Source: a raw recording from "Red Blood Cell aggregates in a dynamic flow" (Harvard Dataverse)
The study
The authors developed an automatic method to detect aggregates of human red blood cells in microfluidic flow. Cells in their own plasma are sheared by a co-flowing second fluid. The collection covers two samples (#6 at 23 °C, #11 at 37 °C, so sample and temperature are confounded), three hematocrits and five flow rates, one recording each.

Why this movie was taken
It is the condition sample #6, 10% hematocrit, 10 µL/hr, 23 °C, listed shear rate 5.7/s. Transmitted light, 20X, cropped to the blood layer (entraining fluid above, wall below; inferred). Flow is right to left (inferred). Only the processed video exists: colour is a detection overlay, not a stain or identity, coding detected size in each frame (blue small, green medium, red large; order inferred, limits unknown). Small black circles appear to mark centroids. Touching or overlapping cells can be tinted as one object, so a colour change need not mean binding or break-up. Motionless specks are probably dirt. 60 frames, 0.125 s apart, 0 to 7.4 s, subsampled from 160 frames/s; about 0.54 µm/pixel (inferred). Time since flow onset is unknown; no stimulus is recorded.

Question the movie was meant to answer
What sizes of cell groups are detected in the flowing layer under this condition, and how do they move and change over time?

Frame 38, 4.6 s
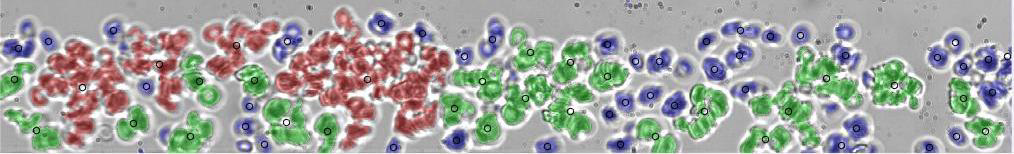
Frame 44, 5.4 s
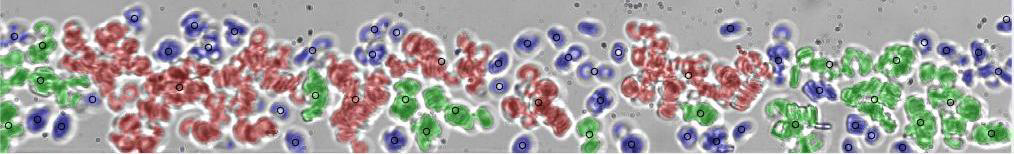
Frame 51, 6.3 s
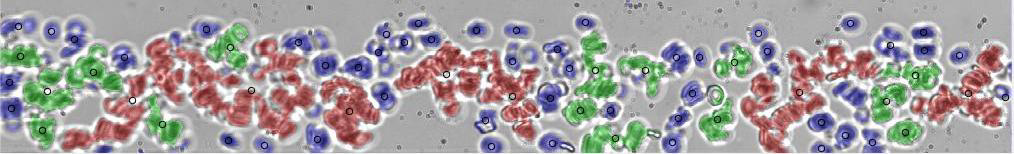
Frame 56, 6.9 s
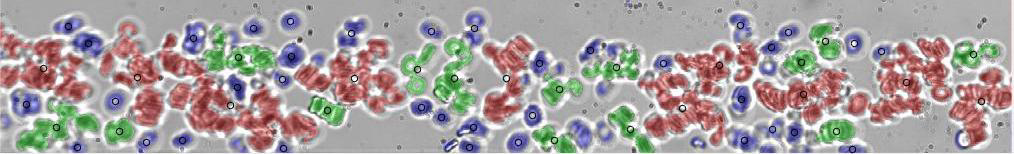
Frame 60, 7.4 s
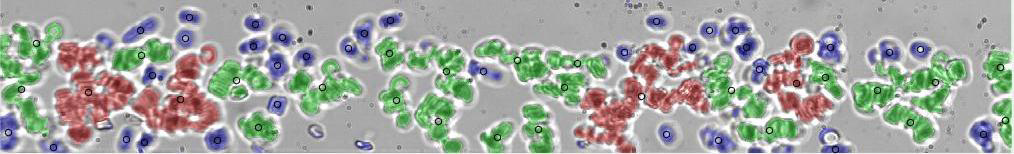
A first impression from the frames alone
Narrow, sharply outlined cells near the wall outrun their neighbours, suggesting overlapping depth layers. Seen: a square-looking cell about 16 µm from the wall keeps its height and advances at nearly constant speed from 6.0 to 6.6 s, about 180 µm/s by my contact-sheet estimate (roughly ±15%). From 6.9 to 7.4 s, thin or ring-like cells move at about 140-160 µm/s when roughly 8-11 µm from the wall and about 90 µm/s at roughly 5 µm. A rod-like cell at 0.0-0.3 s may be faster still. The notes give 20-70 µm/s for haloed, face-on single cells in the same projected strip, and at most about 155 µm/s for deeper cells. Inference: the sharp cells lie nearer mid-depth, while the haloed discs lie near the floor or ceiling. That would explain why slow wall cells are overrun without capture.

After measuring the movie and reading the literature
Sharp and ring-like cells overtake blurred cells
Near the side wall of this thin blood channel, all nine sharply outlined or ring-like red cells that we followed moved faster than every one of 71 haloed cells in the same distance band, probably because the picture flattens fast and slow depths into one layer.

Depth was not measured in any of these movies, so the cause stays an inference. The speed difference itself is clear.

Close to the side wall most cells are haloed discs that creep. In an untruncated set of 85 isolated tracks classed without sight of their speeds, 71 were haloed, with median speeds of 23, 39 and 54 µm/s at 2.5-7, 7-11 and 11-18 µm. Nine crisp or ring-like cells, six sharp and three rings, moved at 82-212 µm/s, and each beat the fastest haloed cell in its band. The square cell held 15-17 µm from the wall for six frames at 185 µm/s. The nine were partly chosen by eye, so 9 of 9 is not a frequency. The early 255 µm/s rod lies just outside the stated strip.

Not everything agrees. Automatic focus scores in this crowded movie did not rank speed, and centre brightness ran weakly the wrong way. Two objects flagged by my sharp-feature detector were slow and looked haloed in the blind gallery. Three haloed cells reached 82-97 µm/s further out.

Two sparser recordings allow a partial test. After control for wall distance and object size, brighter-haloed cells were slower in both (rho -0.53, n=32; -0.52, n=30). Classing by eye narrows the reader's idea. In 5H_Q35, sharp cells (5) and rings (18) outran haloed cells (7). In 5H_Q20, sharp cells (14) were slower than rings (16), and the only haloed cell was fast. So "sharp means mid-depth" is not established; the focal plane may sit between a slow surface and mid-depth, with rings beyond it.

Projection is the likely explanation and also the way in which the two-dimensional recording could create the apparent paradox: a 60 µm deep channel, seen with a 4 µm depth of field, places different depths side by side. A duct estimate gives 0.21-0.32 of mid-depth speed at 3-4 µm from a surface. The cropped, tinted, subsampled export limits tracking but did not repeat frames here. Orientation differs with appearance and was not separated. Settling, adhesion and "overrun without capture" were not tested.

The nearest paper opened, PMC6053157, already reports aggregates overlapping in different planes; PMC4065105 discusses off-plane cells lowering image velocities. The linked methods paper was not found. What remains is a per-cell illustration of a known limitation: overtaking and adjacency in these overlays need not mean that cells meet.

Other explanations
1. Orientation or shape, not depth: about 12% as main cause. For: fast cells are rods, squares and rings, slow ones discs or blobs; orientation was not measured independently of focus, so this is not excluded. Against: the halo link survives control for area [34], though area is a poor stand-in for orientation; a two- to fourfold or larger difference at one depth seems too large (inference).
2. Adhesion or rolling of haloed cells as sole cause: about 5%. Not tested directly. Against: their median speed rises with wall distance, 23, 39, 54 µm/s [37].
3. Mistaken linking: under 3% for the whole effect. Shapes persist over 3-6 frames [18, 28]; shuffling removes tracks [15]. Individual short tracks could be wrong.
4. Selection: fast cells were partly picked because they moved. This could inflate the count, but cannot create the speeds. The 85-cell blind sample is biased the other way, missing tumbling cells.
5. Overlay or repeated frames: under 1% here [25].

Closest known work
PMC6053157 (opened, in parts) is nearest: same device, overlapping planes stated. Left as new: only the per-cell contrast, 9 crisp or ring cells against 71 haloed. PMC4065105 (opened, passages) [27]: finite depth of field lowers red-cell PIV velocity because off-plane cells contribute; same physics, bulk correlation, different channel. JoVE paper PMC4545193: not available [32].

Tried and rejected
Strict segmentation in the main movie: too few objects [11, 22]. Automatic focus scores there: confounded by tint, centroid circles and neighbours, no support [15, 28, 30]. First gallery's main-movie haloed sample was cut at 75 µm/s [34, 35], so it was replaced by an untruncated one [36, 37]. Searches for defocus depth tracking of red cells: nothing relevant [24, 29].

